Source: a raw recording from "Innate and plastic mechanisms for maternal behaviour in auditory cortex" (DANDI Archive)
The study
The authors image calcium in excitatory or inhibitory neurons of the auditory cortex of female mice while playing pure tones, recorded pup distress calls, and calls morphed in tempo. They ask how much of the cortex's sensitivity to pup calls is innate and how experience with pups and oxytocin shape it. 'Prototypical' calls have the most common interval between syllables.

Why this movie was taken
It is one of many recordings made to compare call responses across animals with different pup experience. It shows mouse EV122 (C57BL/6), a virgin female co-housed with a mother and litter; right auditory cortex, in vivo, two-photon. The calcium indicator (type not recorded) is in excitatory neurons; a cell brightens as calcium rises with firing. Prototypical and non-prototypical calls were played; the session name lists j1a (non-prototype), j5b and j6b (prototypes). Sound times are not stored, so no change can be tied to a call. One grey panel; 230 frames over 58.62 s (about 0.26 s apart), an excerpt from raw frames 353-586 of 1220. A 5-frame running mean (1.3 s) and slight smoothing blur brief events; fine flicker is photon noise. No motion or bleaching correction; contrast fixed; scale and orientation not recorded.

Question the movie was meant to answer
Do excitatory neurons in this field change their calcium signal while prototypical and non-prototypical pup calls are played, and if so which cells and when?

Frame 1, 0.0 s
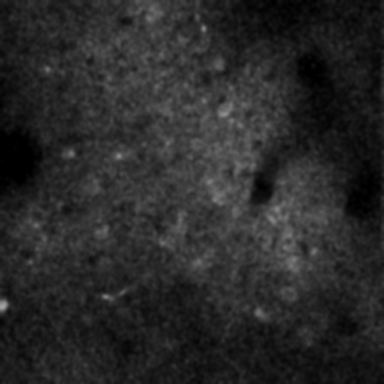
Excitatory, mostly pyramidal, neurons of the right auditory cortex are at low calcium here, with no cell standing out as strongly active. Their indicator brightens when spikes open voltage-gated channels and calcium enters; it then fades over one to several seconds as pumps and buffers clear the ion and the indicator releases it, so each transient is a slow trace of a brief burst. Most of the diffuse glow is neuropil, the felt of labelled dendrites and axons. Within it a few somata show as faint rings with dimmer centres, as expected if the indicator stays out of the nucleus. A thin, kinked bright process in the lower left is probably a stretch of dendrite or axon crossing the plane. The sharp dark gaps are probably blood vessels, which carry no indicator and shadow the tissue beneath.

A compact body at the left margin and a few small spots are brighter, but one frame cannot separate firing from high indicator expression.

In auditory cortex generally, sounds drive sparse subsets of excitatory cells, and pup experience can broaden responses to call tempo. This co-housed virgin tests whether such cells respond to prototypical and altered calls; the evidence will be somata rising above this baseline.

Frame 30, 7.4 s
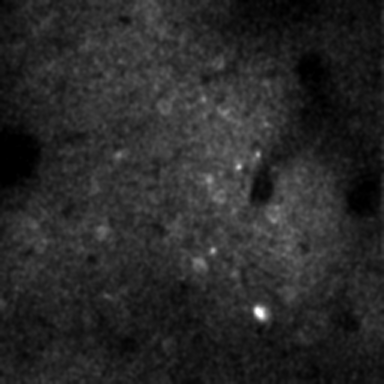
Excitatory neurons now fire sparsely and mostly one after another rather than as a population. An elongated profile, probably a soma with attached dendrite, brightens briefly at about 1.3 s. By 2.6 s a rounded soma below it and a compact body left of the central vessel have jumped in calcium, and both then fade over several seconds. A third cell, near the lower edge and faint until 4.9 s, lights strongly by 6.1 s and remains bright. This fast rise and slow fall fits a burst of spikes followed by calcium clearance. The first two signals halve in about 1.3 and 2.6 s, within the range of virally expressed GCaMP6s in vivo (1.8 ± 1.1 s; PMC4177405), though the indicator here is not recorded.

The kinked lower-left process, nearly lost by 4.6 s, recovers by 6.1 s and shows a branch, almost together with the lower-edge cell. The tissue is steady, so calcium entry is likelier than refocusing.

New pinpoint signals near the vessel and beside the fading soma are probably dendrites or axons cut in cross-section. The left-margin body has dimmed, so its brightness was probably activity rather than expression.

The neuropil shows no matching rise. Spontaneous firing and call responses both remain possible.

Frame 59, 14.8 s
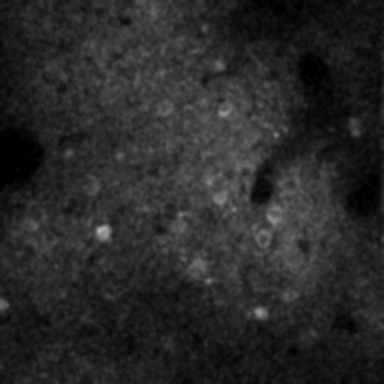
Excitatory firing stays sparse, but twice several cells become active close together. The bright cell near the lower edge loses most of its signal by 10.0 s, then keeps a plateau, as expected if its burst ended but weaker firing or slow clearance holds calcium up. An elongated soma, probably the one active at 1.3 s, lights by 8.7 s along with spots at both ends, likely the bases of its dendrites, and fades by about 11 s. The left-margin body brightens again by 10.0 s, supporting activity over fixed expression. As this first group starts, the neuropil also rises by about 7% between 7.2 and 8.7 s, in still tissue, so many fine processes probably share a weak drive.

A compact body left of the central vessel peaks around 11-12 s. Then a ring-shaped soma in the upper centre brightens slightly and one near the right margin clearly, at 12-14 s, and by 14.8 s a soma in the left half rises sharply while a ring appears below the vessel. This loose clustering could reflect shared sound input or chance; a slight focus shift could also make the fainter rings clearer. No neuropil rise accompanies this second group by 14.8 s.

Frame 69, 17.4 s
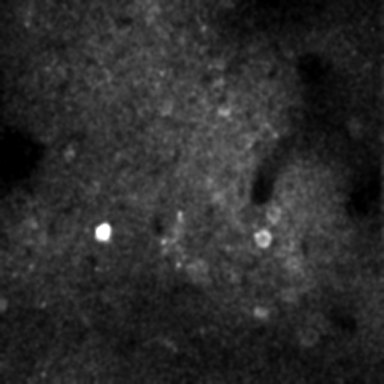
Two excitatory neurons now fire strong, overlapping bursts while most neighbours stay quiet. The soma in the left half, already rising at 14.8 s, saturates the display by about 16 s and stays there, so calcium entry keeps pace with clearance, probably through continued spiking; its true peak is hidden. The ring-shaped soma below the vessel jumps by 15.4 s, peaks near 16.1 s and is fading by 17.4 s, as after a shorter burst. Its dark centre fits a nucleus free of indicator. The ring just above it barely changes, so firing explains this rise better than the focus shift I raised.

Two spots beside the vessel brighten and fade together, probably two cuts through one neuron's processes, and a pinpoint beside the rounded soma does the same. By 17.4 s the elongated soma and its adjoining spots light again, probably the cell active at 1.3 and 8.7 s. Such recurrence could reflect repeated sounds or spontaneous bursting. The right-margin cell has lost about half its rise. The neuropil drifts up by about 5% from 14.8 to 17.4 s, a small, field-wide change that suggests weak shared drive rather than a surge.

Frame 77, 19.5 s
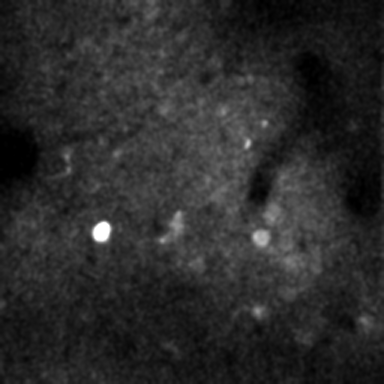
Two excitatory neurons raise their calcium first, and then the tissue starts to move, so later changes increasingly show which part of each neuron the plane cuts. From 17.4 to about 18.4 s the field is still, yet the elongated neuron brightens with its dendrite bases, and the ring below the vessel, which had been fading, brightens again around a still darker nucleus. Both fit renewed spiking. The neuropil is at a small peak near 17.9 s, about 5% above its level at 14.8 s, so other processes may share the drive.

From about 18.9 s the vessels shift sideways. The ring and its dimmer neighbour turn into filled discs together by 19.5 s, as expected if the plane slid from the nucleus into indicator-filled cytoplasm above or below it; indicator crossing into both nuclei at once is less likely. A kinked process appears beside the left vessel and a soma emerges near the lower right, both probably new cuts, and the elongated neuron merges into a continuous body partly for the same reason.

The soma in the left half stays saturated, so its calcium remains high. Two spots beside the vessel brighten from about 18.2 s, before clear motion, so firing in fine processes is plausible.

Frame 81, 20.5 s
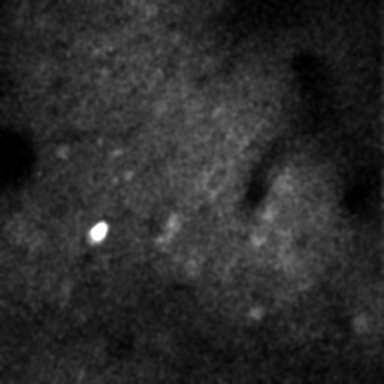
The brain is probably still moving through the imaging plane, so most of this second's change is a new slice through the neurons rather than new firing. The vessels and somata shift together toward the left, the kinked process gives way to a small round spot, and a faint dark-centred outline, probably a quiet soma cut through its nucleus, emerges left of the central vessel. Because each frame averages 1.3 s, this crossfade may hide a quicker movement.

The soma below the vessel dims from a disc to a ragged partial outline by 20.5 s. Calcium clearance after its burst may contribute, but the changed outline points mainly to a different cut. The two spots beside the vessel disappear in the same second, consistent with fine processes leaving focus, though an end to activity would look similar.

The soma in the left half still saturates the display despite its smaller, slanted profile, so its calcium remains high. No neuron shows a clear new burst, and the neuropil does not surge.

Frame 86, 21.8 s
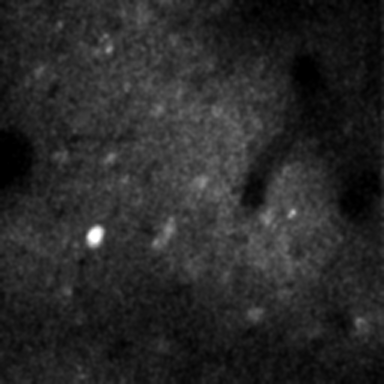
The tissue is still travelling through the imaging plane, so the changes here are mostly new cuts through the neurons, with at most a hint of fresh firing. The quiet soma left of the central vessel turns from a dark-centred outline into a small filled patch by 20.7 s, as expected if the plane left its nucleus for the surrounding cytoplasm. The soma just below the vessel almost vanishes, through leaving focus, calcium clearance or both. A fine dark line, probably a capillary, becomes clearer in the left half.

Sideways displacement is greatest at about 21.0-21.5 s, more than half a soma's width, and is already reversing by 21.8 s. That brief pause is a turning point, not a new resting depth, so even changes within it are weak candidates for activity. A pinpoint right of the vessel and a small cluster at the upper left brighten until about 21.5 s, perhaps calcium entering dendrites or axons, perhaps neurites passing through focus. The saturated soma shrinks but still clips the display, so its calcium remains high; a slow decline may be starting at its edges. The neuropil shows no surge.

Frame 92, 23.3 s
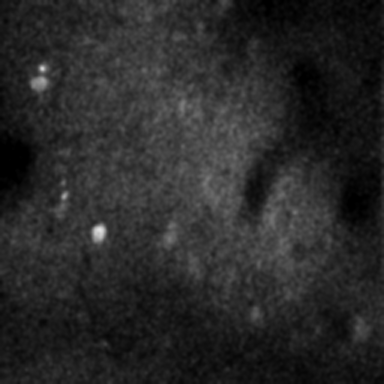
The brain is moving back and again in depth, so calcium changes and new slices through the neurons are mixed here. The central vessel changes outline, one fine dark capillary fades while another appears below the bright soma, and the upper-left cluster and the spot right of the vessel disappear. The elongated soma left of the vessel thins and then returns as a shorter patch, which also points to a new cut.

The long-active soma no longer saturates by about 23 s. Calcium clearance after its burst may have begun, though its smaller profile means that leaving focus could also dim it.

Near the upper-left edge, a spot brightens from about 22.3 s and a rounded soma joins it by 23.0 s. Below, a spot appears at 22.5 s and becomes a beaded row, probably one neurite. Either could be newly active or newly in plane. The neuropil shows no surge, so nothing suggests a population-wide response.

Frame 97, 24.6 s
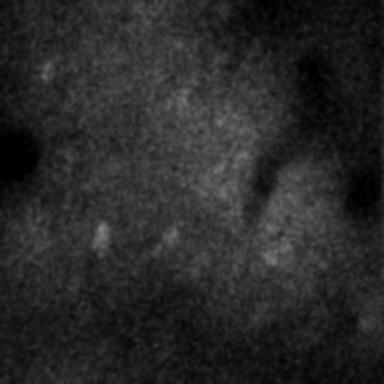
The brain is probably still shifting through the imaging plane, so most signals lost here need not mean that neurons fell silent. The vessels move together toward the right and the central one changes outline, while the spot beside the upper-left soma fades first, the beaded neurite is nearly gone by 24.3 s, and the soma itself, steady to about 24.1 s, leaves only a small displaced streak. Such short appearances, ending as the vessels move, favour passage through the plane over new bursts, though firing may have added to them.

The long-active soma changes from a compact disc to a longer, much dimmer profile. Because its cross-section lengthens as it dims, calcium clearance now looks a more likely contributor, but a cut nearer the cell's edge could do the same.

The elongated soma left of the vessel brightens slightly around 23.8-24.1 s, with a short process attached, then dims. A diffuse patch right of and below the vessel becomes clearer, perhaps an out-of-focus soma. No clear new burst or neuropil surge appears.

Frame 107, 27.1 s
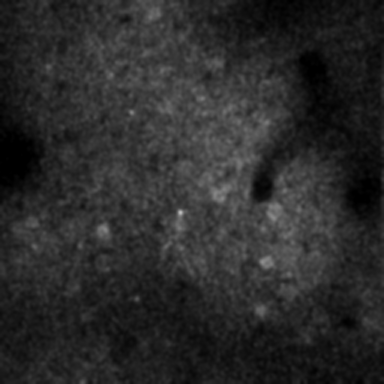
The cortex is sliding back to nearly the position it held before the movement, so the somata that appear here are better read as cells returning to view than as a shared burst. The central vessel changes from a tapering slit to a short, rounded profile between about 25.9 and 26.6 s. As it does, three compact somata emerge together by 26.4 s. The one at the vessel's tip and the lowest sit where the small ring and the lower-edge neuron were seen before 19 s; the middle one was not visible then, so the plane is close to the old one but not the same. Synchronous firing to a sound could look similar, but it would not reshape a vessel.

By 27.1 s a sharp spot appears left of the vessel above a fan of fine strands. It lies at the place of the elongated neuron, so these are probably that cell's dendrites. Fine detail sharpens across the field too, suggesting that motion has slowed; calcium entry may add to the spot.

The long-active soma becomes rounder by 25.1 s, then smaller and dimmer from about 26.4 s, so clearance and the new cut remain mixed. The elongated body itself has largely faded by 25.1 s. The neuropil shows no clear surge.

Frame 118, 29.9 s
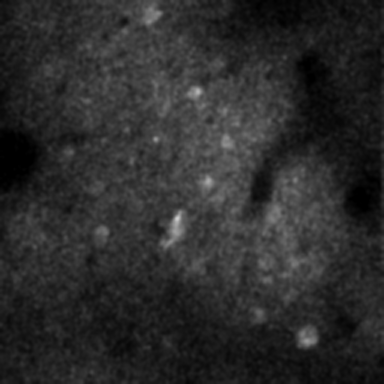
Two excitatory neurons fire while the tissue is briefly steadier, before another depth shift. The central vessel holds its shape to about 29.2 s. Meanwhile the spot and strands left of it join into a tapered soma with two diverging processes, so the fan is this cell's own dendrites, calcium now filling soma and branches. Its position makes it the elongated neuron active at 1.3, 8.7 and 18 s. Near the lower right, a ring-shaped soma barely visible at 27.1 s brightens over about a second from 27.6 s and is bright by 28.7-29.2 s, with a thin process, probably a dendrite, rising from it. Its dark nucleus and the steady vessel favour a burst. Two spots and a short streak at the upper left rise and fade on the same schedule, probably coactive neurites.

By 29.9 s the vessel lengthens, the ring becomes a dimmer disc, and several somata emerge in the upper and central field, so these last changes are mainly a new cut. The neuropil stays a few per cent high from 27.6 to 29.7 s, which could be weak shared activity, though the recent motion makes that reading uncertain.

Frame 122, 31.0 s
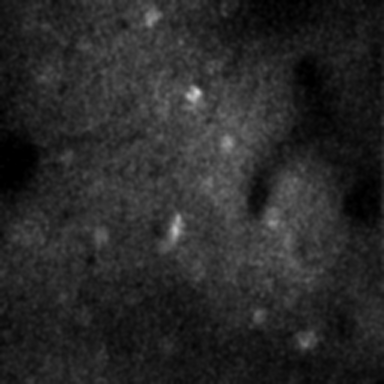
The cortex is sliding through the imaging plane again, so the neurons that brighten now are mostly coming into view. A soma in the upper centre brightens mainly between 29.7 and 30.7 s and stays bright to 31.0 s, while changing from a compact patch to a notched, partial ring. The notch is probably the edge of its indicator-poor nucleus. Its rise follows the tissue displacement closely, and a soma at the top margin rises with it, so the new plane alone could explain the signal; added calcium is possible but not shown.

Other neurons follow different courses as the central vessel becomes longer and more tapered. The tapered soma left of it slims and loses its lower process, while the small soma above, in the place of the compact body active near 3 and 11 s, fades steadily and a nearby pinpoint neurite vanishes, all consistent with leaving the plane. A soma at the vessel's lower tip gains a faint outline by 30.5 s, probably coming into view. The lower-right neuron keeps dimming, through clearance after its burst, the new cut or both. The neuropil dims as the plane changes, so nothing suggests a broad response.

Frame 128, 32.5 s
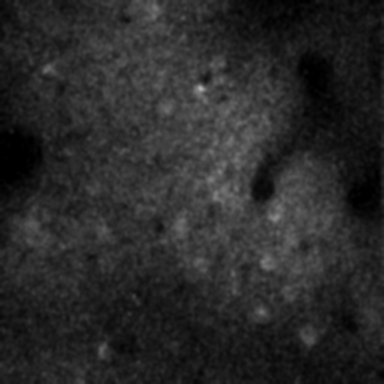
The cortex reaches the far point of this excursion near 31.2 s and then slides back, so the somata seen a second ago are lost mainly because the plane leaves them. The upper-centre soma dims from about 31.2-31.5 s, just as the return begins, and shrinks to a pinpoint by 32.5 s while a small dark gap, probably a capillary, opens beside it. Calcium clearance may add to the loss but is not needed to explain it. The vessel's lower end becomes rounder and darker from about 31.7 s. The tapered soma left of the vessel shortens, then nearly disappears by 32.5 s; because this neuron was active until recently, clearance and the new cut are mixed there. The small soma between them fades too.

A patch at the upper left appears by 31.2 s, at the turning point, close to where a soma showed near 23 s, so it is probably that region re-entering the plane. The small soma below the vessel and the lower-left spot emerge around 32.3 s, during the return, and are also more likely coming into view. The neuropil looks grainier beside the vessel and is at a low level, giving no sign of a shared response.

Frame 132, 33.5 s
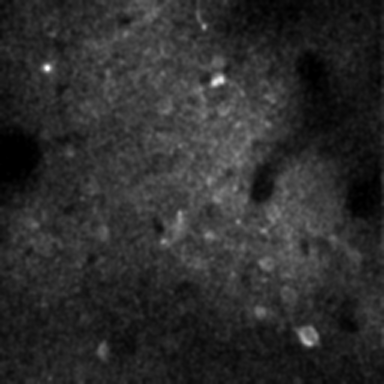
The cortex finishes sliding back by about 32.8 s, and several excitatory neurons and neurites then raise their calcium almost together. At 32.5 s the lower-right neuron is a dim disc although the vessels are already back in place. It turns into a bright ring with a short process mostly after 33.0 s, while the field is steady, so a fresh burst explains it better than a change of depth. In the upper centre, the pinpoint remnant fades while paired spots beside the small capillary grow bright, and the upper-left neurite spot brightens strongly by 33.0-33.3 s, both probably active neurites.

The earlier part of this second is more mixed: the tapered soma left of the central vessel regains its upper process, a kinked neurite appears at the upper margin, and fine strands and faint rings sharpen across the field as the plane returns. The neuropil rises by several per cent to about 33.3 s. The return to focus must account for part of that, but its timing with these onsets suggests a shared drive, whether a sound, arousal after the movement or spontaneous activity.

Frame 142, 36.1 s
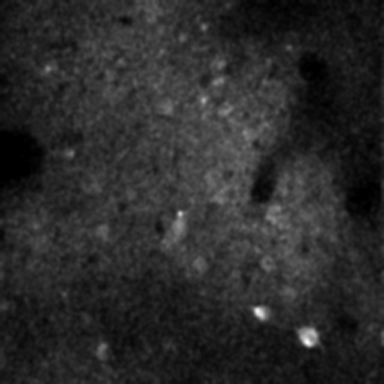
Two neighbouring excitatory neurons near the lower right fire bursts close together, over a smaller shift of the tissue. The small soma beside the ring-shaped neuron, dim at 33.5 s, brightens several-fold by 34.6 s without growing much, then stays bright to about 36 s. Its position makes it the lower-edge cell that burst near 6 s. The ring-shaped neuron keeps climbing to 34.3-34.6 s, at first with its dark nucleus still visible, about half a second ahead of its neighbour. Calcium staying high for nearly two seconds suggests continued spiking or slow indicator decay. Shared input could drive both cells, as could chance.

Depth change may still contribute a little: the ring fills toward a disc by 35.3 s, and a faint quiet soma emerges below the tapered one. The tapered soma's body fills in, with a sharp spot at its upper process, then dims by 36.1 s; this too is probably a modest burst. The upper-left neurite and upper-centre spots fade steadily, the former halving in about a second, as expected for clearance from thin processes. The neuropil settles back over the same interval, so the shared activity is brief and only a small number of cells carry it strongly.

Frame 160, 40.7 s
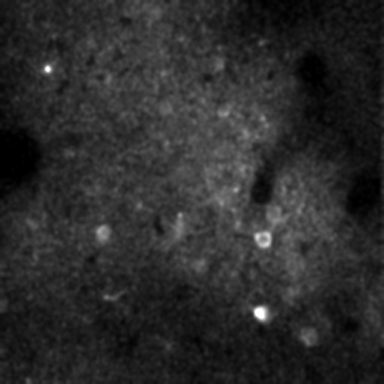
At least two excitatory neurons fire fresh bursts near the end of this interval, while the tissue is relatively steady. Before that, the tapered neuron brightens again near 38.4 s and the left-half soma rises weakly around 38-39 s. The soma below the central vessel appears as a dim ring by 39.2 s, as another ring farther below fades, so a small depth shift may have helped bring it in. Between 39.9 and 40.7 s it brightens several-fold, keeping its dark nucleus while the vessel barely changes, which favours calcium entry over a new cut. Its position makes it probably the cell active near 16 s.

The small lower-right soma dims until 39.9 s, then rises to saturation. Its ring-shaped neighbour only fades, mostly through slow clearance, so the shared drive I suggested is not sustained here. The upper-left neurite spot also jumps after 39.9 s, and the kinked process reappears at the lower left; in steady tissue, both are probably active.

The neuropil begins to rise as these cells fire, by about 5% from 39.9 s. That favours a drive shared by many processes over chance, although it could be spontaneous as well as a sound. The tapered soma fades.

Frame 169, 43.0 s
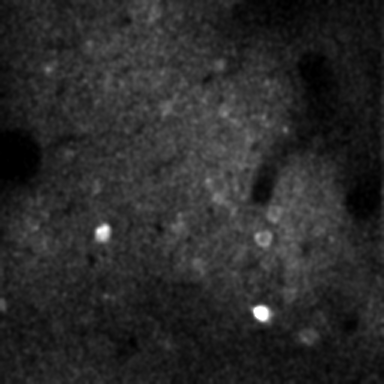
A third excitatory neuron, in the left half, now fires a strong burst while others that were just active decline. Its soma is dim at 40.7 s, brightens by 41.0 s, clips the display from about 41.3 to 42.7 s, then begins to fade at 43.0 s. The rise keeps the cell's position and comes while the central vessel hardly changes, so calcium entry explains it better than a new cut. It is probably the cell active for so long after 14.8 s.

The lower-right soma stays saturated, with a short point that is probably the base of a dendrite, suggesting continued spiking or slow clearance. The ring below the vessel fades steadily after about 41.5 s, halving in about 1.3 s with its nucleus still visible, which supports clearance after a shorter burst. The upper-left neurite spot fades mostly between 41.5 and 42.5 s, and the kinked process is almost gone by 43.0 s, so thin processes clear fastest here.

The neuropil peaks near 41.0 s, about 6% up, and is back to baseline by 42.5 s. The somata therefore start within a second of a brief, field-wide rise, as a shared input would produce. A call could supply it, but so could spontaneous activity.

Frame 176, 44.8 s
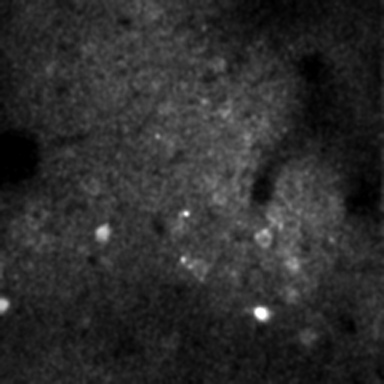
Several excitatory neurons and neurites around and below the central vessel raise their calcium together, in tissue that is almost still. The ring-shaped soma below the vessel first keeps dimming to about 44.0 s, as clearance after its burst would predict, and a thin bright streak crosses the soma above it, probably a neurite. From 44.3 to 44.8 s the ring brightens again with its nucleus still visible, and a soma farther below brightens too. The vessel keeps its outline and place throughout, so renewed calcium entry fits better than a new cut.

Two spots farther left, faint at 44.0 s, sharpen over the same half second. One forms a short beaded row against a faint ring-shaped soma, so it may be that cell's dendrite or a passing neurite. The left-margin body also climbs from about 43.7 s.

The left-half soma fades steadily, supporting clearance after its burst, while the lower-right soma still saturates. The neuropil rises with these cells, by about 5% from 43.5 s and more strongly right of the vessel. Near-synchrony across somata, spots and neuropil suggests a shared input; whether it is a call cannot be told here.

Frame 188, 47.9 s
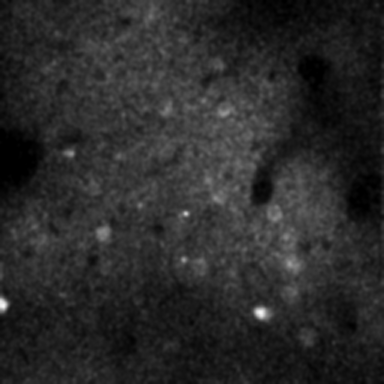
Calcium rises and clears almost in step at two small neurite spots left of and below the central vessel, suggesting two cuts through one active neuron's processes or two coactive ones. Both brighten by 45.3 s, stay bright to about 46.3 s, then fade by 47.9 s. The faint ring-shaped soma beside the lower spot does not brighten with it, so a passing neurite now seems likelier than that cell's own dendrite.

The ring below the vessel peaks around 45.3-45.8 s, then fades nearly to background within about two seconds, at much the pace of its earlier decline near 42 s, so clearance is probably the main cause. The small ring at the vessel's tip looks clearer again as the streak across it fades. A minor depth change cannot be excluded, but the vessel keeps its place. The upper-centre soma and the spot beside the left vessel become clearer through focus, activity or both.

The left-margin body climbs to a plateau from about 46 s, probably through continued firing. The left-half soma keeps fading, and the lower-right soma's saturated core shrinks by 47.9 s, perhaps as clearance begins. The neuropil peaks near 45.5 s, about 8% above its level at 43.5 s, and then sinks, so this shared episode lasts one to two seconds.

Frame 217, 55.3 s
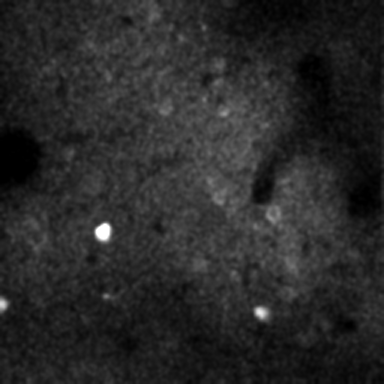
Three excitatory neurons fire renewed bursts. The lower-right soma dims to about 48.9 s, as clearance would predict, then saturates again by 49.7 s and declines to 55.3 s. The left-margin body dims to 51.5 s, climbs from 52.2 s and by 54.0 s is brighter than at its earlier plateau. The left-half soma fades until about 53.4 s, rises several-fold by 54.0 s and clips the display from 54.3 s, nearly five seconds after the lower-right cell. All three hold their positions and the central vessel keeps its shape, so fresh calcium entry explains these rises better than a new cut.

The kinked lower-left process reappears with the left-half cell near 54 s and is fading by 55.3 s. It likewise appeared near 40.7 s, as that soma began its previous burst, so the two may share input. The paired spots beside the upper-centre capillary, last bright near 34 s, also light at 53.5-54 s.

The two earlier neurite spots give way to a spot and streak near a capillary, probably active neurites, which fade by 52.7 s.

The neuropil stays flat during the lower-right burst but rises by about 8% from 52.2 to 53.8 s, as the later cells start. Only those later onsets therefore look like part of a shared episode, sound-driven or spontaneous.

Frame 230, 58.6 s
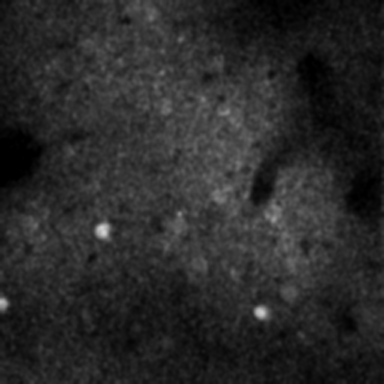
Most of the excitatory neurons that fired last are now clearing calcium. The left-half soma still clips the display at 55.8 s, then dims steadily to 58.6 s in the same place, with the central vessel nearly unchanged, so its burst has probably ended. The lower-right soma declines more slowly, perhaps held up by weak firing. The left-margin body falls to about half by 57 s and then climbs again to the end, probably with a fresh, smaller burst. The kinked process is gone by about 56.3 s; if it shares the left-half cell's input, its thin calibre could explain faster clearance.

A pinpoint left of the vessel appears by 56.3 s, peaks near 56.8 s and is gone by 58.1 s, probably a brief calcium rise in a neurite, lengthened by the averaging. A spot on the rim of the ring at the vessel's tip shows at the same time, perhaps coactive. The ring then turns patchy as faint somata emerge nearby, suggesting a small depth shift.

The neuropil stays flat here, so this last activity is confined to a few cells and processes, and nothing ties it to calls.

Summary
Excitatory neurons in this auditory cortex fire in sparse, repeated bursts, each seen as calcium entering with spikes and then halving over about 1 to 3.5 s. From 1.3 to 14.8 s, cells brighten mostly one after another. The left-half soma then saturates the display from about 16 to 22.5 s, while the ring-shaped soma below the central vessel bursts near 16 s and again near 18.5 s. The elongated neuron left of the vessel recurs most often, near 1.5, 8.7, 18, 28, 35 and 38 s.

From about 19 to 32.8 s, the brain moves through the imaging plane, with a steadier spell near 27-29 s. Vessels reshape as somata appear and vanish, so most changes there are new cuts through cells.

Firing reads clearly again from 33 s, in nearly still tissue. The lower-right soma, already active at 6.5 s, bursts at 34.5, 40.7 and 49.7 s, and the ring-shaped neuron beside it at 29 and 34.5 s. The ring below the vessel fires at 41 and 45.5 s, the left-half soma at 41 and 54 s, and the left-margin body at 46-48 and 54 s. The neuropil never surges, but it rises by about 5 to 8% near 8.7, 18, 41, 45.5 and 53.8 s, and near 33.3 s as focus returns. Cell onsets tend to fall on these rises.

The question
The movie answers this partly. Some excitatory neurons clearly change their calcium: the left-half soma is faint at 0.0 s, saturated at 20.5 s, dim at 29.9 and 40.7 s, and bright again at 58.6 s. The lower-right soma, the ring below the vessel and the left-margin body rise repeatedly with the vessel almost unchanged, which favours firing over a new cut. Changes between about 19 and 32.8 s are less trustworthy, apart from the steady spell near 28 s.

The movie cannot say whether calls caused any of this, or whether prototypes and non-prototypes differ, because sound times are missing. Outside the motion, rising cells coincide with rising neuropil more than chance predicts (correlation about 0.4), so some input or state is shared. Neuropil fluctuations of similar size occur in this mouse during pure tones and in a pup-naive mouse, so they are not specific to calls or to experience.

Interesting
1. The left-half and lower-right somata burst repeatedly and usually look filled, while several others show dark nuclei. They could be strongly driven cells or cells whose indicator has entered the nucleus, which is seen after viral expression (PMC4177405) and linked to disturbed calcium dynamics (PMC5904127). Confidence is low, since a cut beside the nucleus looks the same. Z-stacks with a nuclear marker would test it.

2. The small neuropil rises accompany clusters of cell onsets. Neuropil pools many axons and dendrites and is coherent over at least 200 µm in visual cortex (PMC5519560), so these rises may report shared drive, from sound, arousal or spontaneous activity. Confidence is moderate that they are real, low on the cause. Logged sound times, pupil and locomotion would separate these. The movement from 19 s may belong to an arousal episode too; running does shift cortex in depth (PMC7318612).

3. The kinked lower-left process is visible at 0.0, 6.1, 40.7 and 54.0 s, in still tissue each time it returns, so activity is likelier than refocusing. The lower-right soma rises with it at 6.1 and 40.7 s and the left-half soma at about 41 and 54 s, but no one soma matches all four, so it probably belongs to a neuron out of view. Confidence is low. Imaging with a calcium-insensitive marker and tracing the process would test this.

